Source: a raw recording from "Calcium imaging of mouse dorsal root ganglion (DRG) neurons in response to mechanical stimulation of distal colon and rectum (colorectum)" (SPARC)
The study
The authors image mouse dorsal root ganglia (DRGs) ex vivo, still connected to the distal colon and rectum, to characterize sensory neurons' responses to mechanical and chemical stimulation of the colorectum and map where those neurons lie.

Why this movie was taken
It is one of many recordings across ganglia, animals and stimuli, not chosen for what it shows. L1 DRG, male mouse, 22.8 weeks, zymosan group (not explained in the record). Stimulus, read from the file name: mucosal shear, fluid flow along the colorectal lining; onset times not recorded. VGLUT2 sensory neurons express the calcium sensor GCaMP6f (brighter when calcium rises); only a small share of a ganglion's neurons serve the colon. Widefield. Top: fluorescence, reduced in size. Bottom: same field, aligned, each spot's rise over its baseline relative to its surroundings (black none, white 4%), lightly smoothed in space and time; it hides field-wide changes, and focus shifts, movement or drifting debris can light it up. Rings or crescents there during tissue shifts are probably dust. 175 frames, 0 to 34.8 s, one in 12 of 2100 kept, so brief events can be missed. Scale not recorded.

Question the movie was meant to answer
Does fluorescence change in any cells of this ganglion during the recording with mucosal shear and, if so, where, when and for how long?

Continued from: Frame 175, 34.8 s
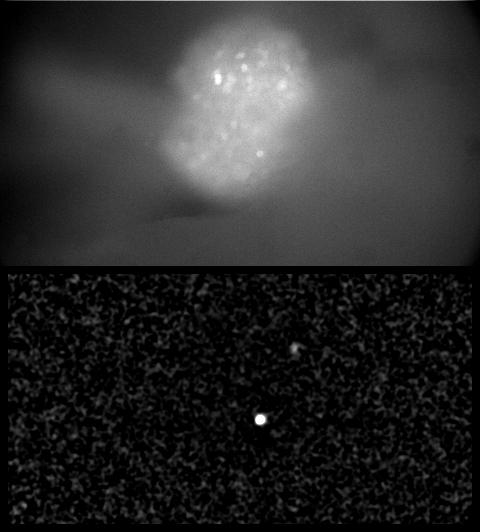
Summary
Sensory neurons in this ganglion send axons to peripheral organs. When spikes reach a soma, calcium enters through voltage-gated channels and GCaMP6f brightens; pumps and buffers then restore baseline. Most somata never visibly responded. A mid-ganglion soma was slightly raised at the start and declined over about 2.5 s, perhaps after an earlier burst. From 14.4 s a spot near the upper margin rose to 2–3% and remained near 2% to the end. It persisted when the ganglion drifted back to its starting position, so steadily raised calcium is likelier than displacement. The clearest neuron, toward the margin of the lower half, brightened briefly at 16–17.4 s and near 19 s, then burst more strongly at 21–24, 24.6–26.5 and 29.5–32.4 s. It reloaded from about 32.6 s and was brightest, and still rising, near the end. A waist neuron rose with it at about 16 and 19–20 s, and again from 21.4 to 24.6 s with two peaks of 2–3%. Calcium rises imply spiking here; no spikes were recorded.

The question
Partly. Fluorescence clearly changes in one lower-half neuron, intermittently from about 16 s to the end. The 34.8 s frame is the best evidence: a discrete soma now shines in the raw fluorescence, about 21% above its resting contrast, where none stood out at 0.0 or 13.8 s. The waist neuron is a probable second responder, faint at 20.2 s and clear at 23.4 s. The upper spot (20.2, 23.4 and 34.8 s) is a probable sustained rise whose cause is uncertain, and the mid-ganglion signal at 0.0 s lacks a visible rise. The whole field also dims by about 5% over the ganglion from 19.4 to 21.8 s; the empty bath dims too, so this is light rather than calcium, and it explains the border glow then. Without flow timing, the movie cannot show that shear caused any of this. Clipping hides peak size in the contrast map, frame sampling can miss brief events, and the last burst's full duration is unknown.

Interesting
1. The marginal neuron fires in separate bursts that grow, the last being the strongest. This could reflect pulsatile flow, rising excitability or spontaneous bursting, perhaps related to zymosan. The intermittency is fairly certain; its cause is not. In a probable distension recording of this same field its soma shows no comparable burst, as a shear-sensitive mucosal afferent might behave; in the lumbosacral ganglia such afferents answer flow but not distension (PMC6513768). Flow-synchronised repeats, no-flow periods and untreated controls would separate these.

2. The marginal and waist neurons start together, within about half a second, near 16, 19 and 21 s, and perhaps faintly at 29.6 s, yet alternate between about 22 and 24.8 s, and the marginal cell then bursts alone. They might share a drive, such as flow over neighbouring receptive fields, but adapt differently, or be independent. Confidence is modest: movement and focus do not explain the swings, but there are few cycles. Traces from all 2100 frames, then local probing of the mucosa, would test this.

3. The clearest responder is inconspicuous at rest, while the brightest somata show no convincing response. Those may have high sensor expression, chronically raised calcium or other target organs. The contrast is clear, the explanation open. Colonic retrograde tracing, a calcium-insensitive reference fluorophore and electrical stimulation of the nerve would distinguish these.

